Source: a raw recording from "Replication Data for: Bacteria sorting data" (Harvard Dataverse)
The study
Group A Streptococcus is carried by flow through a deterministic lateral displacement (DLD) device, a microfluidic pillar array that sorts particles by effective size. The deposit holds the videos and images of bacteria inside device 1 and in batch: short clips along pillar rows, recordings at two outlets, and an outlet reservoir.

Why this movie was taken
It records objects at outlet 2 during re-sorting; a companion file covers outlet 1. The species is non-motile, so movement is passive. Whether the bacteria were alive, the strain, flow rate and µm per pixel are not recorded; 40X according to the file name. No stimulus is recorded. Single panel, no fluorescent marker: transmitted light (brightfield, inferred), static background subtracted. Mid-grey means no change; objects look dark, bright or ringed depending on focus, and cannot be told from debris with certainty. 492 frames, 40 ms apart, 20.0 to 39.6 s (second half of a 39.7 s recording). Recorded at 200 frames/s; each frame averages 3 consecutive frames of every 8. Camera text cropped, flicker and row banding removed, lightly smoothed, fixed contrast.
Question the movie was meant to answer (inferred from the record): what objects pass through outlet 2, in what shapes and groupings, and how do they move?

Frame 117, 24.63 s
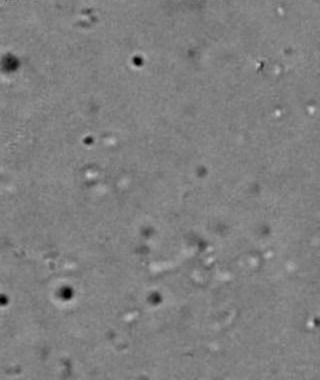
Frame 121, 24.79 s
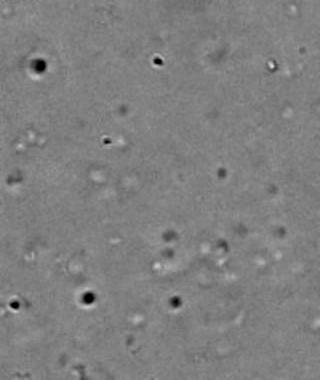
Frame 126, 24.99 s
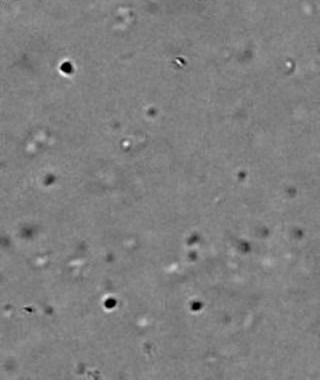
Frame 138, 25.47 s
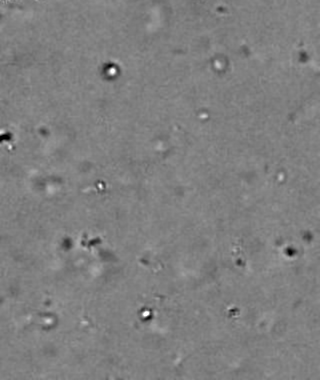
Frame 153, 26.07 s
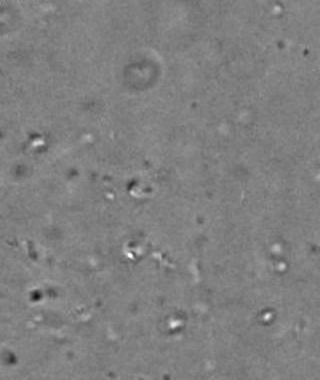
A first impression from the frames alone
One body decelerates almost to a standstill, roughly twentyfold, as if arriving at a wall. Seen: this body enters at about 0.55 field widths per second, crosses focus at about 0.25 to 0.3, falls to about 0.14 by 25.6-26.1 s and about 0.03 by 26.7-27.1 s, while its image goes from dark blur to bright-centred to a widening faint ring (rough contact-sheet readings). The notes report at most sixfold slowing. Inference: it is approaching a no-slip wall, so outlet 2 may deliver objects to a surface where cocci or clumps could be retained. Static background subtraction would erase anything that stuck, so this movie cannot show adhesion, and the suspension seen may under-represent retained bodies.

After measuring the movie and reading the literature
Drifting particles slow as they leave focus
One large particle at a sorter's outlet slows roughly 10- to 27-fold while drifting out of focus, but 461 of 503 tracked objects there also slow down, so the simplest reading is a flow that is slower at other depths; arrival at a wall is possible but was not seen.

What could not be tested comes first: depth is uncalibrated, geometry is unrecorded, and static background subtraction would hide anything stuck. Arrival at a wall and retention therefore cannot be decided here.

The slowing itself is real. One unbroken curved track runs through the kymograph, and a ring fit follows the same body to frame 178. It enters at 0.55 field widths per second, passes focus at 0.30 and reaches 0.12 by frame 150. Late speed is 0.02 to 0.05 depending on the feature followed, so the fall is 10- to 27-fold. Frame averaging cannot create a smooth slowing over 60 frames, and subtraction leaves no marked ghost.

It is not a special event. At this outlet 461 of 503 tracks slow and 4 speed up; at outlet 1, 593 of 757 slow and 34 speed up. Reversing and mirroring the movies reverses the sign, so the tracker is not responsible. Contrast flips are dark to bright in 45 of 46 and 145 of 159 cases, a common direction along the optical axis. Dark, pre-focus bodies are faster than bright ones in 11 of 12 field tiles here and 12 of 12 at outlet 1. Others cross the body's own stall site at up to half a width per second. At fixed focus, speed does not fall downstream, yet 42 of 43 and 135 of 137 bodies are slowing as they cross it. The slowing therefore comes with changing depth. Speed also varies with position, so depth is not the only factor. At focus this body slows like the rest.

The cause is inferred. Small and large objects slow at the same relative rate at both outlets, which favours carriage by fluid over settling. Fluid leaving a shallow channel and turning into an outlet well would do this.

A wall remains possible. Speed against ring radius reaches zero where the ring is lost, and ring growth reads flat in the last, barely detected frames. Against it, the ring widens steadily to frame 180 while horizontal speed falls, whereas fluid near a wall should slow vertically too. No arrest was recorded, and no second extreme case could be verified.

The record is silent, and the source paper was not found in PMC. The nearest paper opened, PMC9246883, already maps depth-dependent speed from brightfield defocus, and PMC13118485 already names reservoir sedimentation as a counting error in DLD. What is left is a local description of outlet flow: sound, but ordinary.

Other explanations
1. Approach to a no-slip wall, 35%. For: speed against ring radius is near linear and reaches zero at R about 30 px, where the ring is lost; the last ring-growth value is flat (-0.8±1.0), which a real stop would also give. Against: growth stays at 8.5-11 px/s over frames 148-180 while horizontal speed falls two- to threefold or more; fluid near a wall should slow vertically too. No arrest was recorded; radius is not a calibrated depth.
2. Gravity settling as main driver, 8%. For: common direction, steady ring growth. Against: no size dependence in 43 and 137 crossings by area (rho 0.18, p 0.25; -0.01, p 0.94) or image strength. Image area is a coarse measure of size, and most objects are much smaller than this body.
3. Slowing with downstream position alone, <3%. Against: at fixed focus speed does not fall downstream.
4. Flow declining in time, <3%. Median speed drifts 0.206 to 0.175 over 20 s, and speed at focus falls weakly with frame at outlet 2 (rho -0.31) but rises at outlet 1 (+0.31): far too little for a 10-fold fall in 2.5 s.
5. Identity switch or processing artefact, <5% to frame 178; after about 186 another body crosses and identity is uncertain.
These are not exclusive of the kinematic statement; percentages for 1-2 concern its cause and overlap.

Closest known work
Nearest: PMC9246883 (opened at passages), brightfield defocus tracking of particles in microflows. Same: depth from defocus, depth-dependent speed including a parabolic profile. Differs: calibrated depth, beads, no DLD outlet; notes scarce near-wall data. Left as new: only that outlet flow in these two movies is depth-graded, a local description.
PMC13118485 (opened at passages): DLD of microspheres and clusters, 300 µL outlets; attributes a 10-20% counting uncertainty primarily to sedimentation in reservoirs and tubing, with added losses from clogging. Same: counts can miss retained bodies. Differs: no outlet trajectories, no bacteria.
PMC4557086 (not opened; abstract): ring detection for out-of-focus tracking.

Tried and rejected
First body tracker locked onto a dark spot in the ring after frame 158; replaced by a ring-edge fit and kept as a second late-speed estimate. High-gain view saturated. Scripts failed on import and on a non-converging power-law fit; unfinished parts rerun. Two other large rings: one went 0.50 to about 0.1 then lost, the other gave non-monotone speeds, so no second extreme case is claimed.
Against my reading: one of 12 outlet 2 tiles has dark slower than bright (0.096 v 0.119); 14 of 159 outlet 1 flips run bright to dark and 34 tracks speed up; speed at focus varies with y at outlet 2 (rho -0.68) and strongly with x at outlet 1 (rho 0.83), so speed is not a function of depth alone; 8 of 164 long outlet 1 tracks end faster than they start. Exponential and linear speed-radius fits do not decide wall against open well.

